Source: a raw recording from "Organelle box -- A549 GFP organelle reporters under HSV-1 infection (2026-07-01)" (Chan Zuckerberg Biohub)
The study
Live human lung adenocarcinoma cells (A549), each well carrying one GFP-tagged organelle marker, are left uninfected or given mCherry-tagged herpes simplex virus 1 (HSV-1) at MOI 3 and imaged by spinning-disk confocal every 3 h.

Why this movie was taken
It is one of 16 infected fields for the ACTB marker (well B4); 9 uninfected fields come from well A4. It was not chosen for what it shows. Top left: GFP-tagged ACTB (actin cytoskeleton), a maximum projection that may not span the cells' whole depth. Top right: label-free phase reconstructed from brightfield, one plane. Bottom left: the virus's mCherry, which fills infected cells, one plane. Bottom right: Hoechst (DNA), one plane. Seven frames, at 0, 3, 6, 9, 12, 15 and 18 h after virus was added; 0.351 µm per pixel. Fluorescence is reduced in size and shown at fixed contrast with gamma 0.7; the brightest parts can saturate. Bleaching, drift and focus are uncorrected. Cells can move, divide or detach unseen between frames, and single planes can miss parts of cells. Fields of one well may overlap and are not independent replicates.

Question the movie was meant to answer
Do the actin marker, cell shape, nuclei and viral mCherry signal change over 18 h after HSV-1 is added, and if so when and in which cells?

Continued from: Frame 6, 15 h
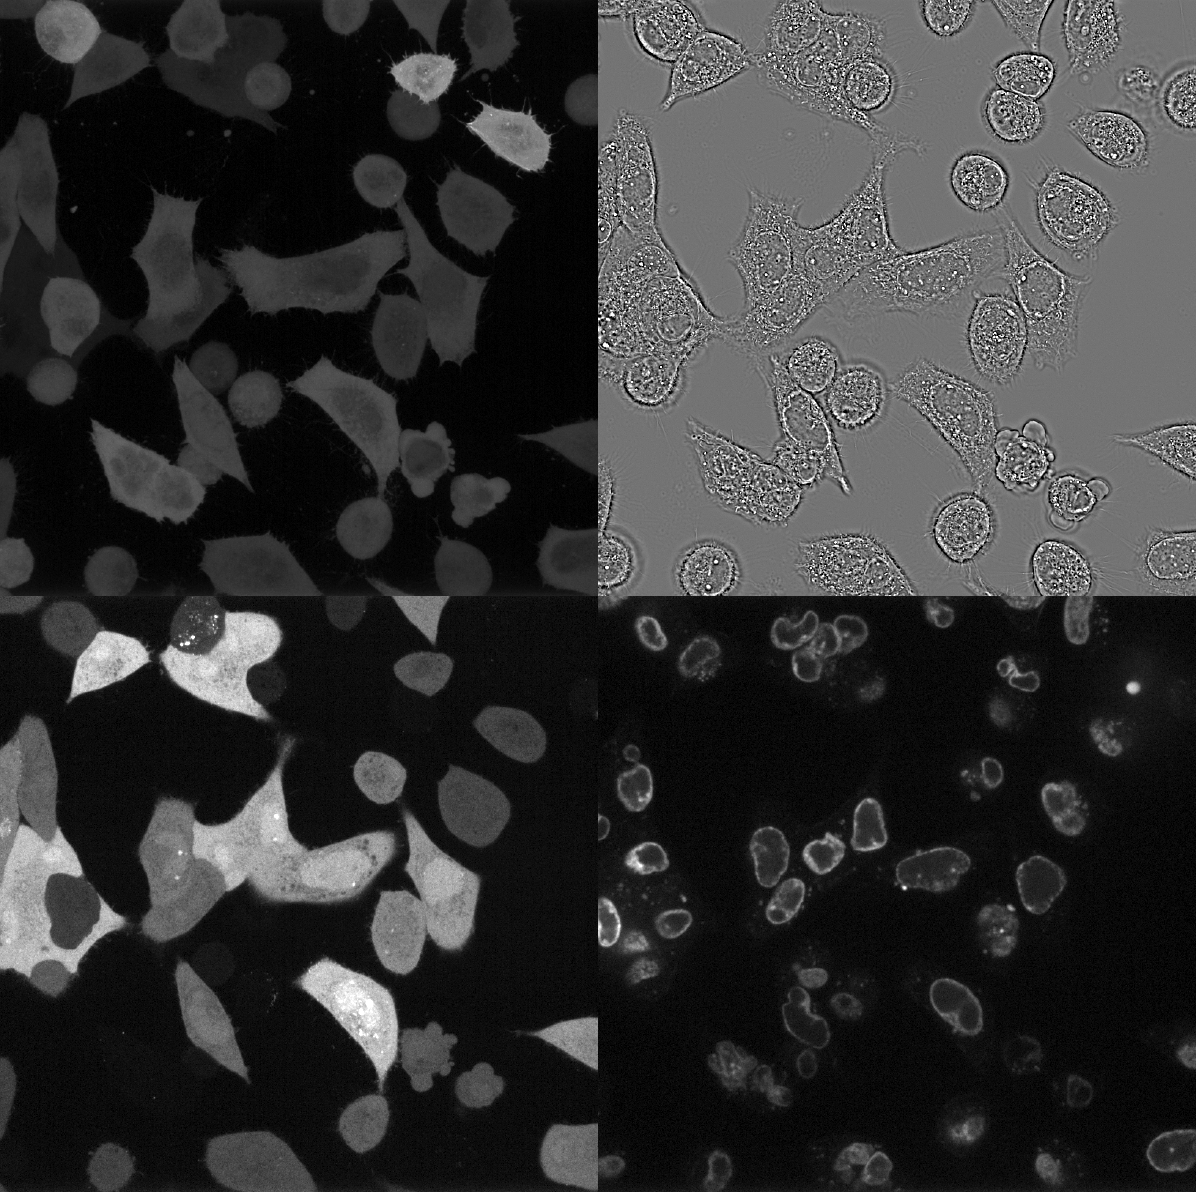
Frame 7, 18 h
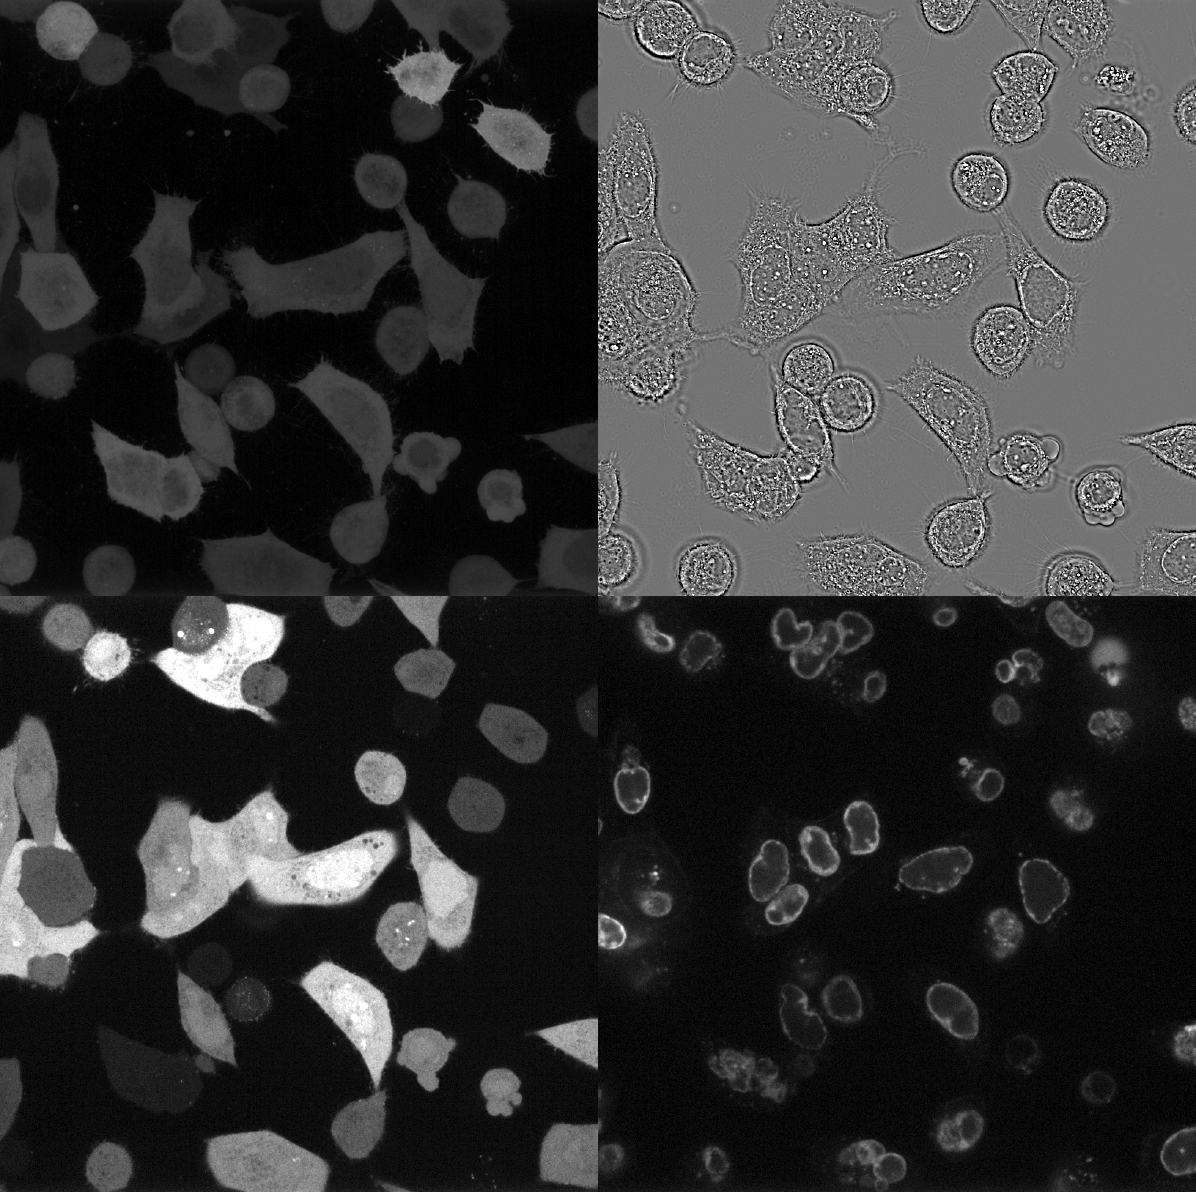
By 18 h, viral expression has reached the late-starting cells, and contraction and spreading still coexist. The lower cluster now shows faint mCherry, and one of the nearby round pair is faintly positive with small puncta, so onset differs by about 12 h across the field. Thin Hoechst rims persist around dark nuclear interiors, consistent with established replication compartments.

A strongly mCherry-positive spread cell near the upper-left margin rounds up, leaving retraction fibres, and another cell at right rounds with modest mCherry. The ACTB-negative mid-sheet cell withdraws its long protrusion. Conversely, the nested cell expands into a polygon. Its even mCherry, far below its host's, argues against fusion and probably reports its own expression.

The elongated cell is now brighter than its ACTB-negative neighbour, further favouring separate cells. On that neighbour's other side, mCherry evens out while ACTB does not, so fusion is unproven. Both blebbing cells persist with fewer blebs; widespread lysis is not evident.

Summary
HSV-1 delivers its genome to the nucleus, and viral genes are expressed and DNA is replicated there. Here mCherry reports that expression, and ACTB shows how the host's actin-supported shape changes. At 0 and 3 h the A549 sheet was mCherry-negative and mostly spread, with active edge ruffles and only one or two cells rounding or retracting. By 6 h many cells had contracted, leaving retraction fibres, although mCherry was clear only in an ACTB-negative binucleate cell. By 9 h the sheet had broken up, about half the cells were positive, some neighbours had probably fused, and one cell had probably divided into two blebbing, bridged daughters. By 12 h about four-fifths were positive, and by 15-18 h the late starters had followed. Meanwhile Hoechst moved from textured interiors to rims around dark centres; in other cells such chromatin displacement accompanies growing replication compartments (PMC6832731). Some cells respread as mCherry rose, others rounded late. Widespread lysis was not evident by 18 h.

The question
All four readouts changed. Shape and ACTB distribution changed first: ACTB-covered area fell from 79% of the field at 3 h to 64% at 6 h and 45% at 9 h. mCherry first appeared at 6 h, spread at 9 and 12 h, and reached the lower cluster only at 18 h. Chromatin displacement was suggestive at 6 h, evident in several cells at 9 h and widespread by 12-15 h. Rounding did not track mCherry cell by cell. Three uninfected fields, imaged alike, did the opposite: they filled their gaps to about 97-100% cover, kept textured nuclei, showed mitoses and never gained mCherry. Two other infected fields contracted on the same schedule. The change therefore goes with the virus well rather than imaging, although one well per condition cannot exclude differences in inoculum or handling. ACTB levels over time cannot be judged because bleaching is uncorrected.

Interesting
1. Contraction preceded detectable mCherry in most cells, and some later respread. Early viral proteins could loosen adhesions before the reporter accumulates, or cells could be responding to the inoculum. I am confident of the order and of the contrast with uninfected fields, not the mechanism. Compare UV-inactivated virus, imaging paxillin and ICP0 every 15 minutes.

2. The two blebbing cells are probably sisters: they appeared where one round cell had been, were joined by a bridge, and gained nearly equal mCherry from 9 to 18 h. Incomplete cytokinesis with high cortical tension would fit; slow death is also possible. In H1299 cells, 70% of cells dividing after infection made no further viral reporter (PMC5676043), so this pair may be an exception. Image chromosomes and a midbody marker every few minutes, with a caspase reporter.

3. Cells probably fused: two ACTB-negative cells by 9 h, and by 12 h an ACTB-dim cell with an ACTB-brighter neighbour, giving even mCherry, intermediate ACTB and several nuclei. Viral fusion proteins on the cell surface could do this, but migration or overlap between frames remains possible. Because ACTB looked even within 3 h there, the late mid-sheet pair with matched mCherry but unequal ACTB may be separate or only newly joined. Test with a membrane label and by photobleaching mCherry in one cell to see whether its neighbour loses signal.

